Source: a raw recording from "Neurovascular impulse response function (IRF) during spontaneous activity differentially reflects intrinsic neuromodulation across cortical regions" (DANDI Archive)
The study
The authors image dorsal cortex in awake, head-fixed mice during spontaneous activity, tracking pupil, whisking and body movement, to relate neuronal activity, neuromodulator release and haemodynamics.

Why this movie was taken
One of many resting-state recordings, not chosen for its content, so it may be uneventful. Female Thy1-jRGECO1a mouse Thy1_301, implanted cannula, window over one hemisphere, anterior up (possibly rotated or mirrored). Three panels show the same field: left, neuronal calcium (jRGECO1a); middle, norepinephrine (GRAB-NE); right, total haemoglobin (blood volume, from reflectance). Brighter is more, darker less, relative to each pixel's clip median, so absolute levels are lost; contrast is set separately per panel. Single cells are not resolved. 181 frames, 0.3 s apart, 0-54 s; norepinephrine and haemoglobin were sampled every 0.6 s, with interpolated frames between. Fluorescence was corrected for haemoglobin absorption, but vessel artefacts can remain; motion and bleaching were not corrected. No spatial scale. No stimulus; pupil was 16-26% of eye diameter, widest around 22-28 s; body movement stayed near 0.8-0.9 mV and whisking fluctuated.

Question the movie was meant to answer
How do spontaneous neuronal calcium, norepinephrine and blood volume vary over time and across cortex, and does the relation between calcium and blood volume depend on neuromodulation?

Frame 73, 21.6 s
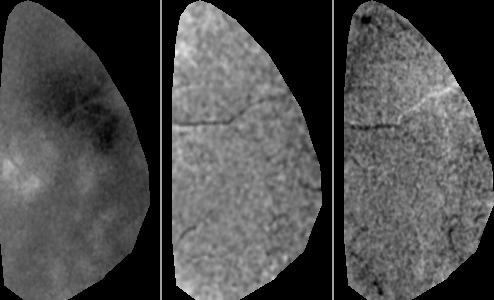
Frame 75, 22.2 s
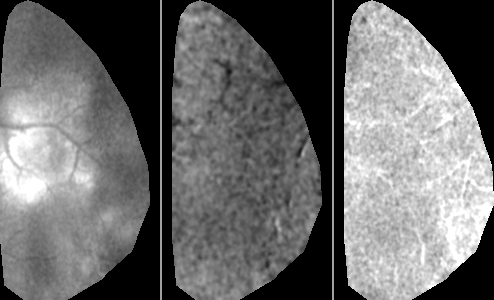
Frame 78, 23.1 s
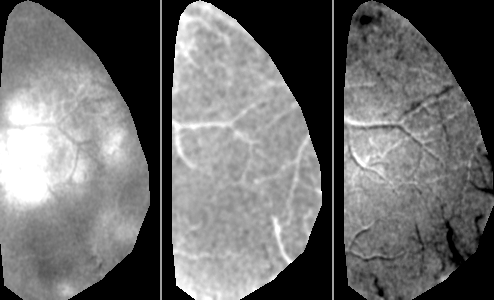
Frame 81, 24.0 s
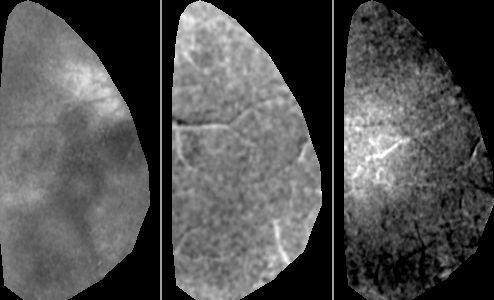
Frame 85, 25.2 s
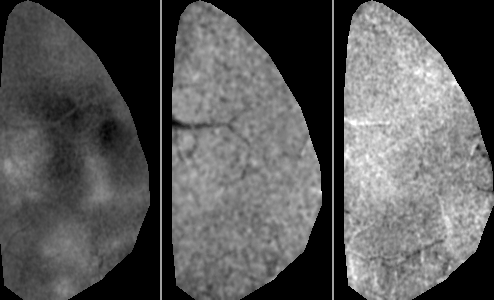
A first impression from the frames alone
Centre-surround blood-volume pattern after a burst train: active tissue spared while the surrounding cortex drains. Blood volume surges everywhere at 22.2 s, then by 24.0 s drains from frontal, lateral and posterior cortex while tissue over the previously firing network stays full; by 25.2 s the window refills. The pattern follows the earlier calcium territory. Local dilation could be opposing a window-wide constriction, or the surround could be actively constricting or losing flow to the centre. The fall coincides with wide pupil and the largest GRAB-NE rise, so noradrenergic constriction that local dilators override is an attractive but unproven explanation. Paired vessel edges at 24.6 s show motion.

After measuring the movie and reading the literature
Active cortex keeps its blood while surroundings drain
Once in this 54-second clip, after the strongest burst of activity in the middle of the cortex, blood volume fell for about 1.5 seconds across the rest of the window but not over the core of the active area; the local part resembles ordinary blood supply to active tissue, and the cause of the wider fall is untested.

Tests that are missing or went against the claim come first. Noradrenergic cause could not be tested: no blockade movie, no pressure or breathing record, no arteriole diameters, no oxy/deoxy split. The centre-surround event is one of nine bursts in this clip, and surround falls after bursts do not appear on average in four of four other calcium movies.

What is seen. After the clip's strongest burst (active calcium +8.2% at 22.8 s), total haemoglobin at 24.0 s was +0.54 uM over the active mediocentral cortex and -1.0 to -1.4 uM elsewhere. The haemoglobin map matched the burst's calcium map at r = 0.91, and survived removal of vessel-motion modes and of vessel-rich pixels. The core was spared; its border was already negative, and the loss grew steadily outwards, with no ring.

What explains it. The local part is ordinary hyperaemia: blood follows calcium by about 0.9 s here, outside the event as well, and by 0.9-1.2 s in four of four other calcium movies, weakest in rec_16137811. The wide part is a dip shared by the window. It lasted three real samples and is the deepest of the clip (p = 0.0006, post hoc). Simple addition of the two does not fully suffice: a linear fit made outside the event predicts 0.78 uM of contrast, and 1.69 was observed. Within this clip the surround also fell after seven of nine bursts, more after larger ones (p = 0.004; 0.035 without this event). So a link between burst, arousal and the dip is plausible, but unproven.

Noradrenaline. GRAB-NE peaked at 22.8 s, and at bursts in four of four NE movies higher NE went with more surround fall (r -0.40 to -0.86, nine bursts each). Against this, eight other NE peaks here produced small or no falls, blood returned while the pupil was wide, and the one NE-blind mutant movie shows a similar negative relation with haemoglobin.

Could processing produce it? Taking every sixth frame of a 10 Hz recording can alias heartbeat and breathing into uniform steps like those at 22.2 and 25.2 s (inferred; a check shows the steps), and interpolation smooths the dip between three samples. Median subtraction hides absolute level, so 'full' means relative to the clip. None of these would draw a map matching the burst; they could produce or exaggerate the uniform dip.

In print. The nearest opened paper, a review (PMC12516802), already describes LC-NE centre-surround flow after sensory stimulation. The source record reports NE vasoconstriction and a calcium-plus-NE model. What remains is one spontaneous example.

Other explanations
1. Noradrenergic constriction overridden locally. For: clip-largest GRAB-NE (+1.42 at 22.8 s) just before the fall; pupil 24-26% at 22-28 s; across 9 bursts per movie, more GRAB-NE goes with more surround fall in 4 of 4 NE movies (r -0.65, -0.86, -0.41, -0.40; small n, uncorrected; main includes this event). Against: the other 8 NE peaks in this clip gave only -0.36 to +0.08 uM; blood returned at 25.2 s with pupil still wide; NE-to-HbT r at +0.6 s only -0.27; the NE-blind mutant gives -0.33 at +0.6 and +1.2 s (one movie), so such correlations do not prove NE action. Blockade movies were not available. About 40% for this event.
2. Surround constricted by, or losing flow to, the active centre. For: surround falls after 7 of 9 bursts here and scales with burst size. Against: no ring, deepest loss far away; no average effect in 4 of 4 other movies; surround calcium was raised, 2-3.6%, at the burst. About 15-20%.
3. Motion or vessel edges as the source of the map: excluded as main cause, about 5%. 
4. Fluorescence leakage or median subtraction: HbT is from reflectance, lags by about 1 s; under 3%.

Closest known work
Nearest opened: PMC12516802 (review). It proposes that LC-NE redistributes flow to active regions by constricting others, and describes a 'center-surround effect' on flow after sensory stimulation, with localized short hyperaemia under enhanced NE (citing Bekar 2012). Same: spatial idea and agent. Differs: sensory stimulation, not a spontaneous burst with simultaneous calcium and GRAB-NE. Left as new: one spontaneous example.
PMC3519408 (Bekar 2012): tried, not available; known only through the review.
PMC4922613 (opened): local plus global hemodynamics in awake mouse visual cortex, global part correlated with pupil. Differs: visual stimulation, and dilation went with more absorbance (more blood), the opposite sign.
PMC7758068, PMC10592480: not opened, search openings only.

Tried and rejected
- Dark ring beside the active area: rejected.
- Vessel motion as source of the map: rejected.
- 22.2 s rise as a burst response: rejected, r 0.01 and similar steps elsewhere.
- My own first claim that other bursts barely moved the surround: withdrawn. It used post-burst levels; changes from pre-burst fall in 7 of 9.
- My own first claim that the gain was typical: withdrawn. It compared with frames selected for contrast; the unselected comparison is at the 95th percentile. The kernel fit that crashed in a check was rerun in a check.
- Active-above-surround counts (8/9, 8/9, 5/9, 9/9, 8/9) are not evidence by themselves: random times give 0.80-0.96.
- NE-to-HbT correlation as proof of NE action: rejected, mutant sensor similar.
- Pupil versus HbT with local coupling removed: r about -0.5 in main, 776 and 870 at zero lag, -0.09 in 793 and -0.25 in 811 (2 s bins, few independent samples).

